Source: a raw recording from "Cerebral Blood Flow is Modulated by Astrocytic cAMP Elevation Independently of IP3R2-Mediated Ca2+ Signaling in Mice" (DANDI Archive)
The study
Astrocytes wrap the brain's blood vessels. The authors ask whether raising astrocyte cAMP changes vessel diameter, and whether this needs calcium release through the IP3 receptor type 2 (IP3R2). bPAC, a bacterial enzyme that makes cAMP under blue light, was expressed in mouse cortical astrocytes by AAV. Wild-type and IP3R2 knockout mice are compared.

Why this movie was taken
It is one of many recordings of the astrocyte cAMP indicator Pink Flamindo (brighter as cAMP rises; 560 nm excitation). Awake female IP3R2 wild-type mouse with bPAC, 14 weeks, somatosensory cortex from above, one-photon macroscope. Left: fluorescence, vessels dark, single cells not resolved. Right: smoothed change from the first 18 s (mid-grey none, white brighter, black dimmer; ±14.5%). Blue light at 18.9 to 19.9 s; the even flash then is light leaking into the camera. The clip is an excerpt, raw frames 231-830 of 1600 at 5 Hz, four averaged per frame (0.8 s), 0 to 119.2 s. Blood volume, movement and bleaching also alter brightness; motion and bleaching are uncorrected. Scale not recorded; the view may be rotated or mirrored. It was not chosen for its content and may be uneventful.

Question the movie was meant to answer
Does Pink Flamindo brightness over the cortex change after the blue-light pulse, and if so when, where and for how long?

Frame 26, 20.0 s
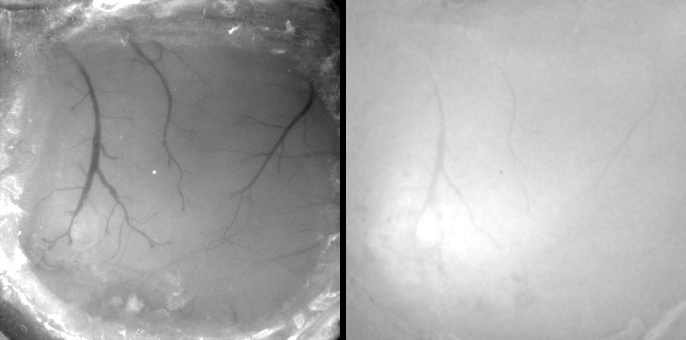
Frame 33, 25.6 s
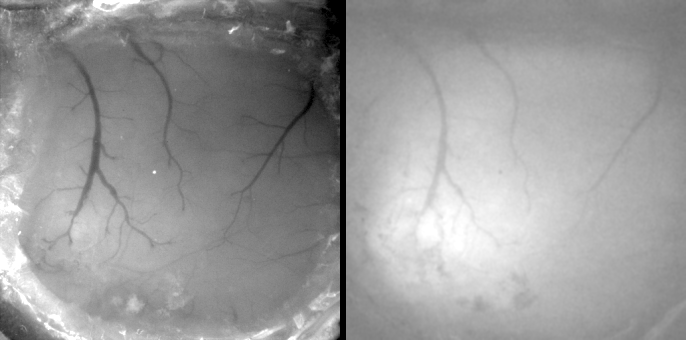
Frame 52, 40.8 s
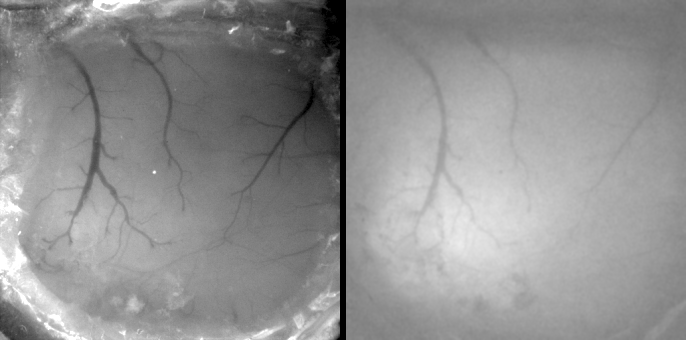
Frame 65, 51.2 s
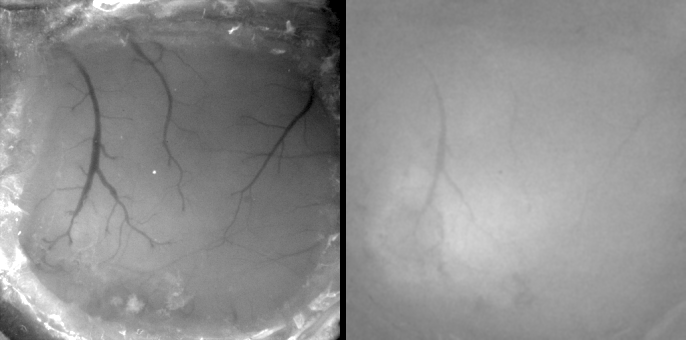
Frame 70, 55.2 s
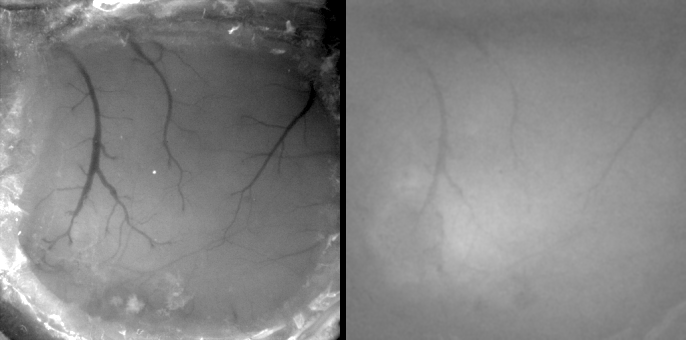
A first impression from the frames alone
The territory that brightens hardest first becomes the first to lose its signal. Frames: at 20.0 s an oval area at the end of this branch is among the brightest parts of the change map, and it stays close to saturation to about 30 s. From about 44 s it is dimmer than cortex across a straight border, and by 57.6 to 68.0 s it is a dark hollow near baseline while its neighbour still exceeds it. A thin, beaded dark line runs along the border from about 23 to 57 s. One response with one clearance rate would keep the same spatial ranking, so the crossover implies different kinetics. Knowledge: PKA can activate PDE4, so a larger cAMP load can speed its own breakdown. Inference: these astrocytes may have stronger phosphodiesterase feedback or a different bPAC to indicator ratio. The oval matches a bright area in the raw fluorescence, so a larger photochemical component, faster bleaching, local blood absorption or overlying membrane are serious alternatives. The border recurs in another recording from this mouse, so it is a fixed feature.

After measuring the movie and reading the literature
Neighbouring cortex patches lose their cAMP signal differently
In two of two recordings from one mouse, two adjoining patches of cortex brightened about equally after a flash that switches on cAMP production in astrocytes, yet across a sharp fixed border one lost half its signal 4 to 7 seconds sooner; the cause is untested.

What is missing comes first: there is no movie without bPAC, no haemoglobin channel and no map of expression or blue dose, so the cause below is a judgement.

One second of blue light raises Pink Flamindo brightness across the window for tens of seconds. The question is why a patch among the brightest at first is an early loser. The display panel clips there, so I rebuilt brightness from the unclipped panel.

The effect is real in one mouse, in 2 of 2 recordings. Just after the pulse the oval (15.4%) and the strip across the border (15.6%) are equal. Half is gone at 31.9 s in the oval and 35.8 s in the strip; 32.4 and 39.0 s in the second recording. In each, 12 of 12 fast-side blocks beat 23 of 23 slow-side blocks, and the gap survives without drift correction and after removing shared fluctuation. True rank reversals occur against cortex further right, not against the adjoining strip. The early-fading area is larger than the oval and includes weaker cortex (12.9%). The dark beaded line follows a bright rim that also responds less in absolute terms.

Movement is at most 0.05 pixel and late levels match. Averaging four raw frames (0.8 s), 8-bit coding and display do not create a 4-7 s gap. The excerpt omits raw frames 1-230, so earlier stimulation cannot be checked.

A larger load speeding its own breakdown fits poorly: amplitude does not predict half-time here (Spearman 0.05 and 0.01), weaker cortex fades equally fast, and an equally bright strip fades late. I favour a smaller load partly hidden near the indicator's plateau (about 40%), through less bPAC per indicator or less blue light. The midpoint is earlier in the fast patch (30.6 v 36.8 s). Against this, rates are also higher there, shift and stretch fit about equally, and in the second recording the signal still climbed after the pulse, so it was not fully saturated. Local blood volume stays open (about 25%): left cortex dips slightly below signal-poor cortex during decay, and the early patch in another mouse undershoots.

The border is in 0 of 4 movies from other subject ids. Matched pairs of unequal duration occur in three of those four and in none of 402 pairs in the fourth, so I make no claim about mice in general.

The source paper was not found, so whether it shows this is unknown. The nearest paper opened shows dose-dependent duration in cells; what is left as new is one sharp decay border in one mouse, which uneven expression or light could make.

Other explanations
1. Local blood-volume rise from about 35 to 75 s subtracting light, about 25%. Test needed: haemoglobin-sensitive channel; cannot be run. For: -3% is plausible; left cortex falls below midtop cortex during decay (60-64 s: 1.51 v 2.07%; 76-80 s: -0.43 v -0.22%); the early patch in 271/270 undershoots. Against: no lasting undershoot (left equals midtop by 92-100 s in both recordings); fast fluctuations are the same size across the border (slopes 1.00, 0.96; r 0.99, 0.98); removing common-mode fluctuation leaves the gap, though that cannot remove a slow local change.
2. Faster clearance in these astrocytes (phosphodiesterase or export), about 20%. Test needed: inhibitor or graded dose; cannot be run. For: rates 13-27% higher in both recordings; stretch better in the left region of 297 (rmse 0.74 v 0.85). Against: small margin (oval 0.89 v 0.91), residuals contain vascular noise.
3. Load-driven PKA-PDE4 feedback (first reader), about 5%. Against: weaker left cortex (12.9%) falls equally early, equally bright strip (15.6%) falls late, correlation about 0. Amplitude is a poor proxy for load, so not excluded.
4. Blue-induced photochemistry, about 7%. Against: little increase without bPAC in HeLa cells. No in vivo control here.
5. Motion, bleaching, clipping, coding or frame averaging, about 3%.

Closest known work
Nearest opened: PMC5544736 (passages read): Pink Flamindo with bPAC in HeLa cells; peak and duration depended on blue-light duration, and blue light alone did little. Same sensor and enzyme; no map of duration across cortex. Left as new: a fixed sharp border between cortex patches of matched brightness and unequal duration, in one mouse.
PMC6981284 (passages read): cortical astrocytes in vivo with Pink Flamindo; cell-to-cell amplitude differences to noradrenaline, argued not to come from probe level. Differs in stimulus, two-photon scale, and in amplitude rather than decay.
PMC10487464 (passages read): thinned-skull macroscope, blue LED on astrocytes in somatosensory cortex; concerns Gq and vessels, warns that blue light may itself act on blood flow.
PMC9858506 (abstract only): uneven cAMP signalling across the whole heart; another organ.
PMC4346272 (abstract only): states that long PDE4 forms are activated by PKA; no spatial astrocyte data.

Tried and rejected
- Right panel for amplitude ranking: clips at 14.5%.
- Half-time maps near the upper window edge: weak signal, leak and vascular events; not used.
- Light-leak counts as a blue-dose map: leak mixed with the rising signal; no usable dose map.
- Shift v stretch to separate load from clearance: nearly equal fits, inconclusive.
- Vessel-trunk width: fluctuates about ±3%, no clear dilation in this trunk; says nothing about microvessels.
- Full saturation of the indicator at pulse end: contradicted by the further climb in 297.
- Dark seam as pure dilution by bright static light: weakened, since absolute change also drops along it.
- Amplitude-matched pair scan as proof of patches in all mice: 0 of 402 in 16130280, and vessels contaminate it.
- Half-time maps correlate across mice in camera coordinates (0.70-0.85), so the large-scale gradient may partly be light geometry or window edge.

